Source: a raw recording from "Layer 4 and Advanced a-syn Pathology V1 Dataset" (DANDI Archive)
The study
Alpha-synuclein preformed fibrils, which seed Lewy-like aggregates, were injected into mouse primary visual cortex (V1), and neuronal calcium was imaged there in living mice months later. Thy1-jRGECO1a mice were used for the advanced stage (11-13 months), Scnn1a-Cre:GCaMP8s mice for layer 4 (3-6 months).

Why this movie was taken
It is a spontaneous activity run in Thy1-jRGECO1a mouse 1166, 12 months after injection; the file does not say whether this mouse got fibrils or was a control. Two-photon imaging at 10 Hz of jRGECO1a, a red calcium indicator in excitatory neurons that brightens when they fire; it does not label aggregates. Left: fluorescence, fixed contrast. Right: same field, dF/F above each pixel's 30th percentile in this clip, black 0% to white +20%; fine speckle is noise and embossed edges are tissue motion. Excerpt of raw frames 882-1481 of 3000, four averaged per frame (0.4 s), 0-59.6 s, rigidly aligned and smoothed in time and space. Bleaching is not corrected. Scale not recorded; the picture may be rotated or mirrored.

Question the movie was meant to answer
What spontaneous calcium activity, if any, do V1 excitatory neurons show in this field, where and when?

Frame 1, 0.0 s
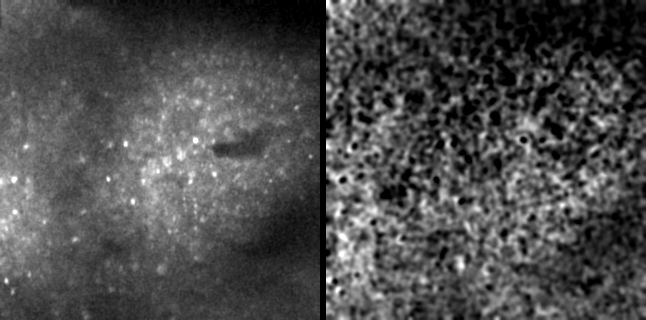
The tissue is primary visual cortex of a living mouse, where excitatory neurons fire even without a stimulus, driven by recurrent cortical input, thalamic input and brain state. Each burst of spikes opens voltage-gated calcium channels; jRGECO1a binds the incoming calcium and brightens quickly, then loses half its signal within about 0.1-0.2 s in V1 of Thy1-jRGECO1a mice [PMC6181368]. This run asks which neurons do so, alone or together, 12 months after injection. In other work, cortical alpha-synuclein pathology raised spontaneous activity and synchrony [PMC8643497], but this mouse's treatment is unknown.

No soma clearly stands out yet, although the neuropil is already several percent above its baseline. Its diffuse fluorescence, probably from dendrites and axons, surrounds a few faint, rounded profiles that may be somata. A dark, elongated gap is probably a blood vessel, which excludes the indicator. The small, sharp bright points are too compact for most cell bodies; they fit the unresponsive jRGECO1a that accumulates in lysosomes [PMC4846379], or lipofuscin in aged neurons, and their brightness alone does not indicate firing or aggregates.

In dF/F, many of these points are dark, some with bright rims, as expected from slight tissue displacement. One compact bright patch in the close-up is a candidate active cell, but only a rise and decay over the coming frames would establish that.

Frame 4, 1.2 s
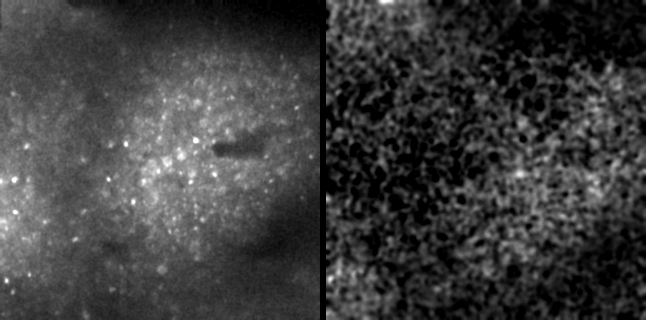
The neuropil to one side of the field loses its diffuse jRGECO1a signal over about a second, while the neuropil below and beyond the presumed vessel stays modestly raised. A fading of this speed could be calcium being cleared from dendrites and axons after shared activity that began before the clip. Tissue movement is at least as likely: the dark, rimmed points weaken over the same interval and the fluorescence looks slightly crisper, as if the brain were settling back into its usual position and focal plane.

The earlier candidate cell is already gone by 0.4 s, along with much of this displacement pattern, so it was probably not a resolved calcium transient. A small spot near the brighter presumed somata, just below the vessel, stands out at 1.2 s and is a new, weak candidate that needs to persist and decay. No neuron yet shows a convincing rise and fall, and no synchronous firing of the population is evident.

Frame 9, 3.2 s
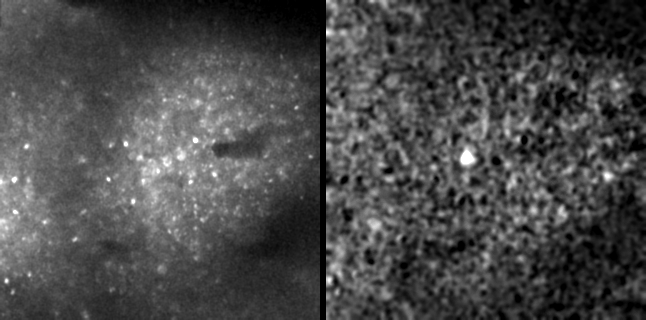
One excitatory neuron now fires, giving the clip's first convincing calcium transient. It lies in the group of brighter presumed somata, on the side away from the vessel. Its jRGECO1a signal is barely above background at 2.4 s, clear at 2.8 s and beyond the +20% display limit by 3.2 s, when the cell also stands out in raw fluorescence. A compact, soma-sized rise that grows in place, without a paired dark edge, fits calcium entering during a burst of spikes better than displacement. Temporal smoothing blurs the true onset, and the decay is still to come.

The neuropil dims further until about 2.4 s, then brightens broadly by 3.2 s. Shared input to dendrites and axons could cause this, as could a small focal shift. Two fainter spots, one beyond the vessel and one in the opposite, dimmer neuropil, are only candidates. The 1.2 s candidate near the vessel did not persist and was probably noise.

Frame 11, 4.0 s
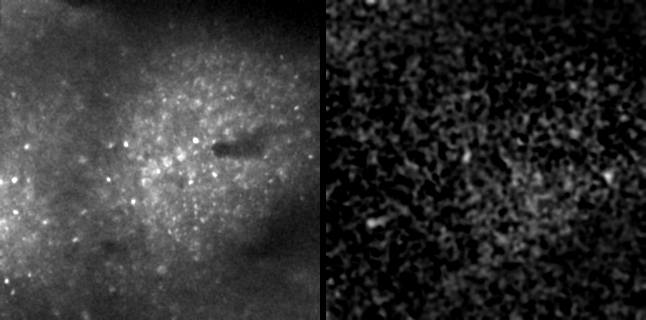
The first neuron completes its transient as calcium is pumped out and buffered after its burst. Its jRGECO1a signal still exceeds the display limit at 3.6 s, over a smaller area, and only a faint remnant is left at 4.0 s. This rise and fall in one place confirms a brief burst. It looks about 1.5 s long, but temporal smoothing spreads even one 0.4 s event over about 1.2 s, so the firing itself was probably shorter than a second.

The two candidates, beyond the vessel and in the dimmer neuropil, both brighten at 3.6 s and remain above their surroundings at 4.0 s, so they are now probable active cells. The second has a short tail, perhaps a proximal dendrite. Both peak slightly after the first neuron, so the three overlap loosely; that could reflect shared input or chance.

The neuropil falls across most of the field by 4.0 s but stays slightly raised below the vessel. The fixed bright points keep their brightness within a few percent, so a focal shift is not evident; the end of shared activity in dendrites and axons is the likelier cause, though still unproven.

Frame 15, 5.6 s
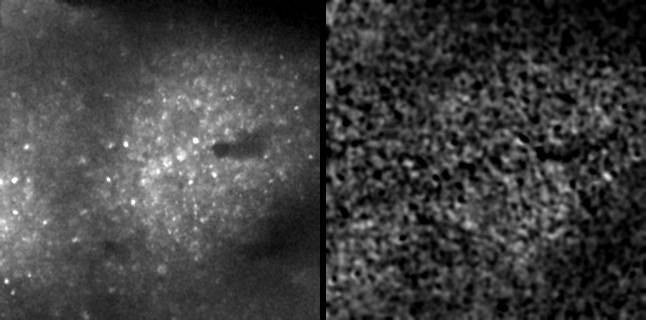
The two probable cells lose their excess jRGECO1a signal by 4.4 s, as expected when calcium is cleared after a short burst. The cell in the dimmer neuropil does not return, completing a rise and fall that supports it as a brief transient. The spot beyond the vessel reappears in the same place at 5.2-5.6 s; it may be firing again, but it is weak and dark streaks lie close by, so this second event is less secure.

A fourth, weaker candidate brightens over a faint rounded profile between the two neuropil regions. It emerges around 4.4-4.8 s, is clearest at 5.2 s and is less distinct by 5.6 s. That would fit a modest burst, but its decay is unproven.

The neuropil reaches its low at 4.4 s, then brightens across nearly the whole field. Dark points and a sharpened dark vessel edge show that the tissue sits slightly off its usual position. That offset was already present at 4.4 s and barely grows during the rise, and the fixed points do not change in brightness, so movement explains the brightening poorly. Shared synaptic drive or arousal could produce it. No synchronous burst of somata accompanies the rise.

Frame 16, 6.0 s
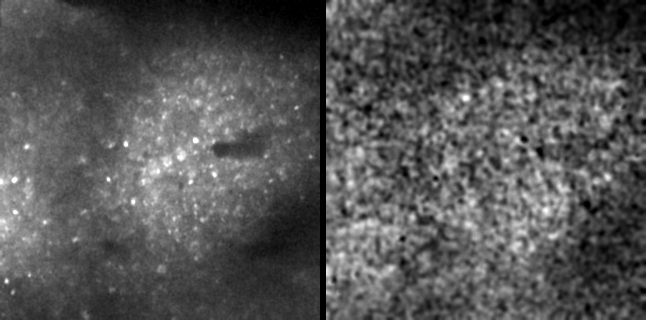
The neuropil brightens further and almost everywhere at 6.0 s, while no soma or group of somata fires strongly enough to stand out clearly. The tissue is also starting to slip sideways: many dark points and streaks seen at 5.6 s soften as it crosses its usual position, so their disappearance does not show that it is still. The slip is far smaller than a soma and could not by itself brighten diffuse neuropil across the field, and the fixed points keep their brightness, which argues against a large focal shift. Calcium entering dendrites and axons across the population, perhaps with arousal as the animal moves, is the likelier reading, though behaviour was not recorded here.

The increase is strong in both neuropil regions and weak in the shadowed tissue at the margins. The spot beyond the vessel is still faintly raised but barely exceeds its brightened surroundings, so a second burst there is unproven. A small new spot on the far side of the brighter neuropil, away from the main soma group, is only a candidate.

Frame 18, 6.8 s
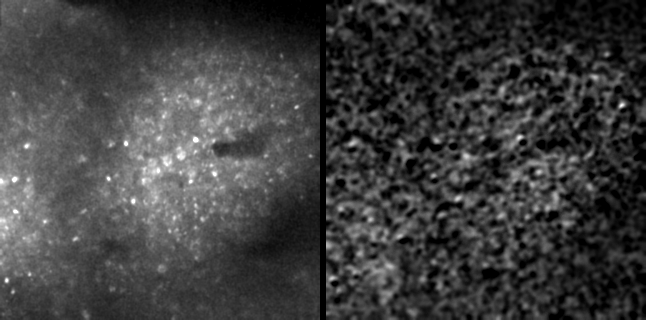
The neuropil holds most of its raised jRGECO1a signal until 6.4 s, then loses much of it across the whole field by 6.8 s. Over the same second the tissue slips sideways by less than about a tenth of a soma's width, so the sharp points and vessel show bright-dark edges facing a new direction. So small a slip displaces the points but cannot dim broad neuropil, and the points keep their brightness, so a focal shift is not evident. A fall within one frame suits the fast decay of jRGECO1a once shared input stops. The coincidence with movement suggests a brief change in the animal's state, but that is a guess.

The fall is uneven: neuropil just below the vessel and in the opposite bright region stays modestly raised, perhaps from residual dendritic and axonal calcium.

No soma shows a new convincing burst. The 6.0 s candidate fades by 6.4 s and is lost by 6.8 s, too brief and weak to confirm, and the spot beyond the vessel is no longer distinct. A new bright spot near the far margin coincides with a fixed sharp point, so it is probably movement.

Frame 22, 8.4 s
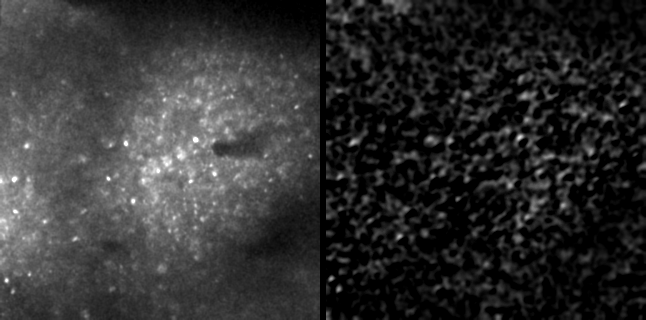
Two probable brief bursts occur while the neuropil quietens. A compact spot beyond the vessel appears at 7.2 s, peaks at 7.6 s and fades through 8.0-8.4 s. In the dimmer neuropil, the place where a cell fired at 3.6 s brightens again from about 7.2 to 8.0 s and fades by 8.4 s. It adjoins a fixed point, but the tissue's offset stays constant as it fades, so movement explains it poorly. Calcium entry and clearance in the same cell fit better.

The neuropil stays moderately raised until 7.6 s, then loses jRGECO1a signal across most of the field by 8.4 s, leaving only weak patches around and below the vessel. The fixed points carry bright-dark edges throughout because the tissue has settled in its shifted position; they do not dim, so neither sideways movement nor a focal shift is evident. Waning shared input to dendrites and axons is the likelier cause.

A spot at the edge of the main soma group builds from 7.2 s, but it is weak and close to a fixed point. At 8.4 s a rounder, soma-sized spot appears between the two neuropil regions; it may be a neuron starting to fire, but it lies beside fixed points and needs to persist.

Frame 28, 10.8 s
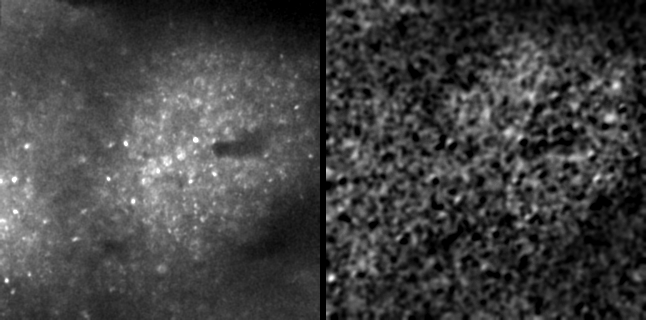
A second clear neuronal burst occurs, at the edge of the main soma group on the side away from the vessel. The cell's jRGECO1a signal is a faint rounded patch at 9.2 s, peaks sharply at 9.6 s, weakens at 10.0 s and is gone by 10.4 s. That compact rise and fall fits calcium entry during brief firing, then clearance. A fixed point lies beside it, but its much weaker signal lingers after the cell has faded, so displacement alone does not explain the event.

The 8.4 s candidate persists weakly at 8.8 s and then fades; a small burst remains possible. Beyond the vessel, one compact spot appears at 9.6 s, stands out most at 10.0 s and stays raised to 10.8 s, before the surrounding neuropil peaks, so it is a probable active cell. A second spot, clear at 10.8 s, lies where one brightened at 7.6 s and may be the same cell firing again. Their decay is still to come.

The neuropil brightens at 9.6 s and most strongly by 10.8 s, in a patch on the vessel's opposite side from the bursting cell. The dark-edged fixed points reflect an offset that does not change during this rise, so local dendritic and axonal activity explains it better than movement.

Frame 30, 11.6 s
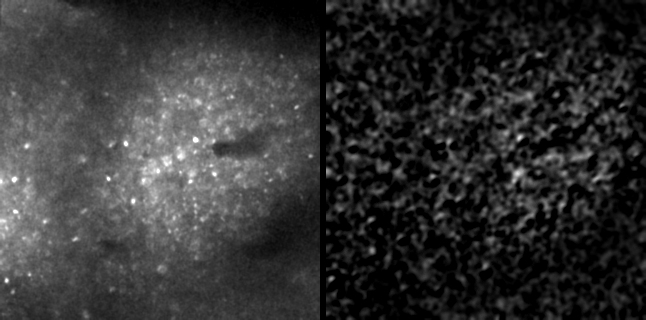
The neuropil loses its raised jRGECO1a signal in two steps, partly by 11.2 s and more by 11.6 s, leaving only a modest elevation around and below the vessel. Calcium clearing from dendrites and axons as shared input wanes fits this sub-second fade. The fixed points keep their bright-dark edges, facing much the same way, and keep their brightness, so the tissue is neither returning sideways nor evidently leaving focus. The residue near the vessel recurs after earlier falls too, and might be more persistent local activity.

Beyond the vessel, the two candidate cells weaken by 11.2 s and are lost by 11.6 s. The first had stood out most while the neuropil was still rising, and both are compact with the tissue offset steady, so brief bursts are probable. They are weaker than the burst at 9.6 s, and their final fade overlaps the fall of the background.

A compact spot just below the vessel stands out at 11.6 s. It adjoins a fixed point and may be movement; it needs to persist and decay. No soma shows a clear new burst.

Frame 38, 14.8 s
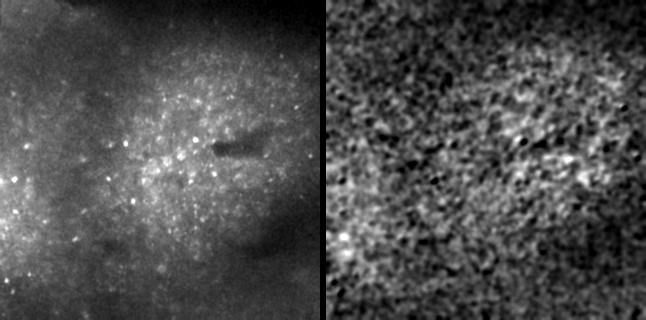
Two neighbouring excitatory neurons fire in close succession at the margin of the main soma group, on the side away from the vessel. The first stands out as a rounded patch at 12.8 s, within half a soma's width of the burst at 9.6 s, so it is probably the same neuron firing again; the second joins it at 13.2 s. Both still hold excess jRGECO1a signal at 13.6 s and have lost it by 14.4 s. They keep their soma-sized shape while the surrounding neuropil dims, so a focal shift explains them poorly and calcium entry followed by clearance fits well. Overlapping bursts in adjacent cells could reflect shared input, but two cells may overlap by chance.

In the opposite neuropil region, two more compact patches brighten. One begins by 14.4 s and both are strong by 14.8 s, without paired dark edges, so they are probably neurons starting to fire; decay is still to come. The neuropil rises with them, mainly there and around the vessel. The tissue stays almost exactly still during this rise, the dark fixed points marking only its standing offset, so shared synaptic drive explains it better than sideways movement.

The 11.6 s candidate below the vessel did not persist.

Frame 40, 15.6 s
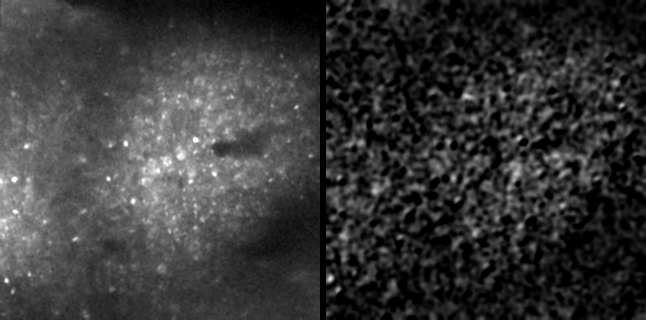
The two neurons in the opposite neuropil region end their bursts at different times, as calcium is pumped out and buffered after firing stops. One loses its excess jRGECO1a signal by 15.2 s; its neighbour is still bright then and is only a faint remnant at 15.6 s. The first fades while the surrounding neuropil is still partly raised, and the second holds its soma-like shape as that background declines. A general focal shift would dim both together, so these are now well-supported brief transients. Their overlap could reflect shared input, but two cells may coincide by chance.

The neuropil dims moderately by 15.2 s, then sharply across the field by 15.6 s, with weak residue mainly around and below the vessel. Calcium clearing from dendrites and axons is the likelier cause: the dark-edged fixed points show an offset that stays constant, and they do not dim with the neuropil. The bright spot left at the far margin adjoins a fixed point and is probably displacement. No new soma clearly fires.

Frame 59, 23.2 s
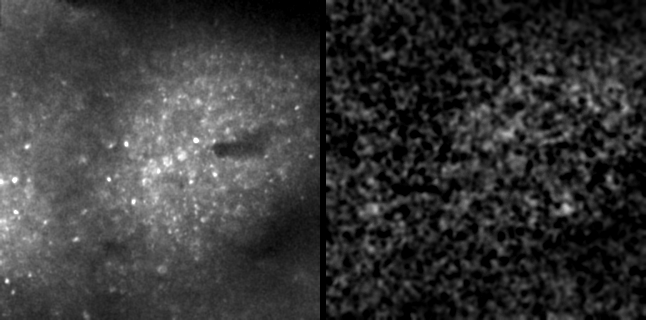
One neuron in the opposite neuropil region fires repeatedly while the cortex around it settles. It is the cell that outlasted its neighbour at 15.2 s: its compact jRGECO1a signal returns at 16.8-17.2 s, fades at 17.6 s, comes back at 18.0 s, is strongest at 18.4-18.8 s and is gone by 19.6 s. It keeps one place although the tissue slips back to its usual position between 17.6 and 18.8 s, so displacement does not explain it; separate bursts with calcium clearance between them do. The first neuron of the clip also brightens weakly in its own place at 16.8-17.2 s, a possible smaller burst.

The neuropil rises broadly at 16.8 s, falls by 17.6 s, recovers slightly at 18.4 s and stays low from 19.6 to 21.2 s, when little calcium activity is detectable in this plane. It brightens across the field at 21.6-22.0 s, drops at 22.4 s, and rises again at 23.2 s mainly around and above the vessel. That unevenness suits changing local input to dendrites and axons better than one uniform focal shift.

Two compact patches at 23.2 s, one below the vessel near the tissue margin and one in the opposite neuropil, may be neurons starting to fire.

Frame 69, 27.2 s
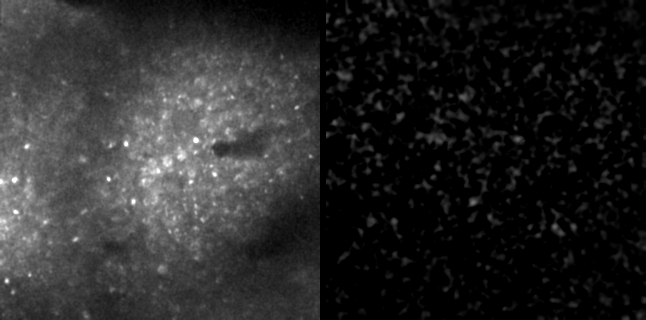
A neuron below the vessel, near the tissue margin, probably completes a brief burst. Its soma-sized patch, bright at 23.2 s, still stands out at 23.6 s as the neuropil around it dims, and is lost by 24.0 s. In the opposite neuropil, the cell that fired repeatedly at 14.8-18.8 s brightens weakly again at 24.4 s and is gone by 25.2 s, which could be another small burst. The place in the dimmer neuropil that was active at 3.6 and 7.6 s brightens at 25.6-26.8 s, outlasting part of the fall in its background, so a weak repeat is probable there too. The other 23.2 s candidate is lost without a clear decay.

The neuropil passes through two rounds of raised jRGECO1a signal separated by a lull. At 24.4 s the opposite region brightens alone while tissue near the vessel stays low; by 25.2 s the rise is broad, it peaks at 26.0 s and collapses across the field by 27.2 s. The tissue hardly moves sideways and the fixed points keep their brightness, so shared synaptic drive is more plausible than an axial shift, which remains unexcluded. No soma fires strongly.

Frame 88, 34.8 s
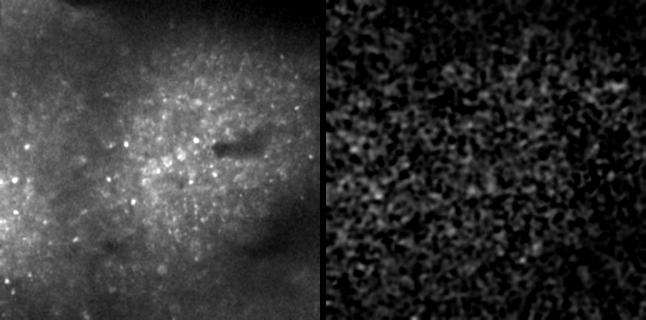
The cortex stays in a quiet spell for somata, while its neuropil rises and falls several times. The jRGECO1a signal recovers slightly at 28.0 s, falls at 29.6 s to one of its lowest levels so far, and then rises sharply across the field at 30.4-30.8 s, the strongest rise of this spell. It subsides by 31.2 s, lingers at 31.6-32.0 s in the opposite neuropil alone, and rises again at 33.2 s and 34.8 s with dips between. Bleaching cannot explain a signal that recovers, sideways movement is slight, and a rise confined to one region argues against one uniform focal shift. Shared input to dendrites and axons, waxing and waning over a second or two, is the likelier cause.

One compact patch in the dimmer neuropil brightens at 30.4 s, peaks at 30.8 s and is gone by 32.0 s, a possible weak burst. At 34.4-34.8 s a spot beyond the vessel lies close to the cell active at 10.0 s and may be a weak repeat; its decay is still to come. Two spots in the dimmer neuropil barely exceed the raised background and are only candidates.

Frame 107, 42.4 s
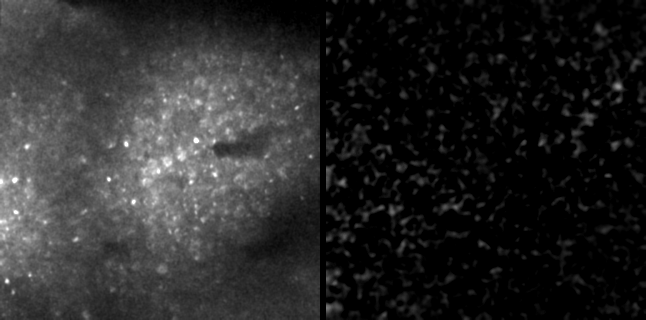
The cortex remains in its quiet spell, broken by one broad rise in the neuropil that lasts almost two seconds. The jRGECO1a signal raised at 34.8 s is largely gone by 36.0 s. A small rise at 36.8 s comes while the tissue is displaced sideways, with paired edges at the fixed points, so movement may contribute there. The signal then stays low until 39.6 s, climbs across most of the field by 40.4 s, holds with its peak at 41.6 s and collapses by 42.4 s. The tissue is nearly still during this larger rise and the fixed points do not brighten with it, so shared input admitting calcium into dendrites and axons is more likely than movement, although no strong somatic burst accompanies it.

The candidates in the dimmer neuropil are lost by 36.0 s. The sharp spot at 36.0 s coincides with a fixed point, so movement is likelier than firing. Beyond the vessel, a compact spot brightens at 42.0 s and is fainter at 42.4 s, in the same place as the cell active at 10.0 s; that recurrence makes weak firing by the same cell plausible.

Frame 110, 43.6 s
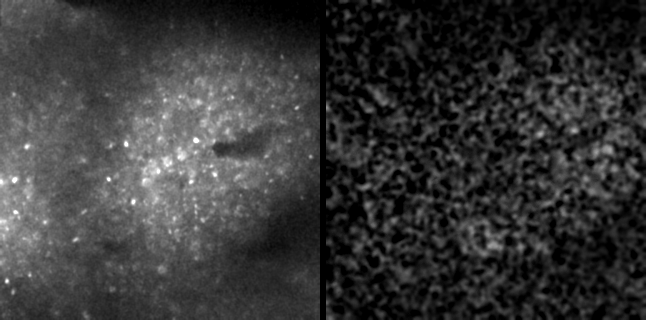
The cortex drops to one of its lowest levels in the clip and then enters another neuropil rise, this time uneven. At 42.8 s the jRGECO1a signal is almost at background everywhere, so little calcium activity is detectable in this plane. It climbs slightly by 43.2 s and clearly by 43.6 s, most strongly around and beyond the vessel and in a patch at the lower margin of the bright neuropil, less in the opposite region. Calcium entering dendrites and axons under locally stronger shared input would fit, but an axial focal shift across uneven tissue could look the same. Strong paired edges are absent, so sideways movement is a weaker explanation for the broad rise.

No soma fires strongly. The spot beyond the vessel fades by 42.8 s, completing a small rise and fall at a place that has brightened before, so a weak burst is plausible though unproven. Two small spots beside the vessel appear at 43.2 s and strengthen by 43.6 s; they might be active cells or processes, but they lie along the vessel's edge, where slight movement could also brighten them.

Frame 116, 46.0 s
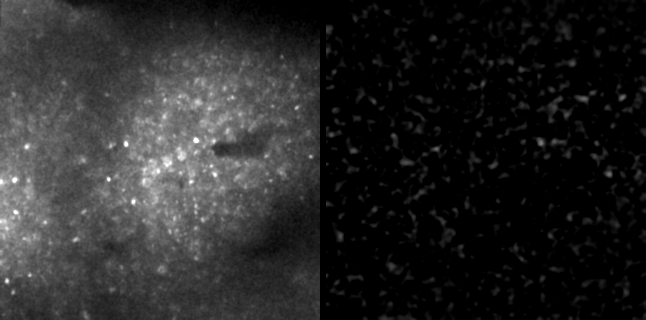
A neuron in the opposite neuropil probably fires a brief burst as the cortex goes through another lull and broad brightening. Its compact spot is barely visible at 44.4 s, clear at 44.8 s, still present at 45.2 s and lost by 45.6 s. It lies away from the nearest fixed bright point and fades while the neuropil around it stays raised. Calcium entry and clearance therefore explain it better than movement, although it is weaker than the earlier strong bursts.

The uneven rise at 43.6 s collapses by 44.0 s, lingering longest beyond the vessel. The jRGECO1a signal climbs again by 44.8 s, peaks at 45.2 s most strongly in the opposite neuropil, and is almost gone by 46.0 s. This shift in the strongest area could reflect differing local input to dendrites and axons, but axial motion across uneven tissue remains possible.

The vessel-edge spots never become a clear transient. A spot beyond the vessel is clear only at 45.6 s, but lies where one brightened at 42.0 s, so very brief firing by the same cell is possible.

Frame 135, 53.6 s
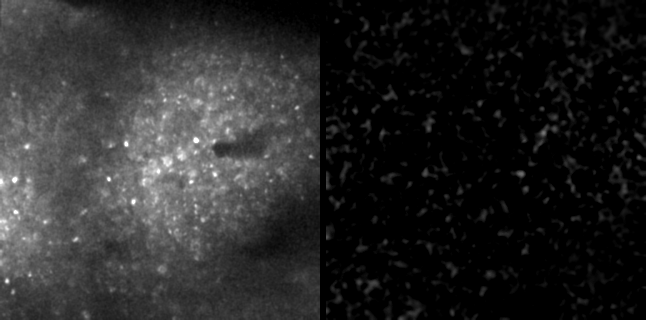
The cortex shows only weak somatic events while its neuropil alternates between lulls and rises. The jRGECO1a signal climbs slowly from 46.8 s to about 49.2 s, most strongly in the opposite neuropil and lower tissue, and is low again by 49.6 s. It recovers at 50.4 s, dips at 51.2 s, spreads across the field at 52.0-52.8 s with greatest strength on the upper side, and is nearly gone at 53.6 s. Shared input of differing local strength could move calcium into and out of dendrites and axons this way. However, axial motion or tilt of uneven tissue could also shift the strongest area, and small sideways slips occur around 49 s.

Two compact spots are weak candidates. One in the opposite neuropil brightens at 48.4 s, is clearest at 48.8 s, persists at 49.2 s and is gone by 49.6 s, a probable small burst. The other, near a faint rounded profile between the neuropil regions, is visible at 50.8-51.6 s while the background dips, in the place suspected at 5.2 s; it barely exceeds noise, so firing there is possible but unproven.

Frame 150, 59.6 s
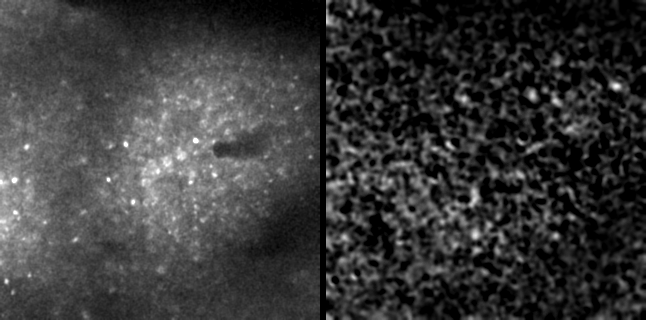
One excitatory neuron beyond the vessel, at the outer edge of the bright neuropil, bursts strongly. Its compact jRGECO1a signal is absent at 55.6 s, clear by 56.4 s, peaks near 57.2 s at about 20% above its surroundings, is still distinct at 57.6 s while the neuropil dims, and is gone by 58.4 s. Calcium entry and clearance explain this better than a focal shift. It is the strongest local transient since the first neuron's, and it comes from the place that brightened at 9.6-11.2 s and more weakly at 42.0 s, so one cell has probably fired repeatedly. The spot returns at 59.2-59.6 s, suggesting another burst whose decay falls beyond the clip.

A second, weaker spot above the vessel appears at 57.2-57.6 s, is gone by 58.4 s and also brightens near the same place at 59.2-59.6 s; it is a probable active cell. The neuropil rises weakly at 54.4 s, broadly at 56.4-56.8 s and again at 59.6 s, with lulls between. Other compact spots at 59.6 s are only candidates, as the stronger speckle at the clip's end may reflect less temporal smoothing.

Overall, the clip shows sparse, brief bursts in scattered neurons, densest in its first 16 s but continuing to the end, some repeating in one cell, and no convincing population-wide somatic burst.

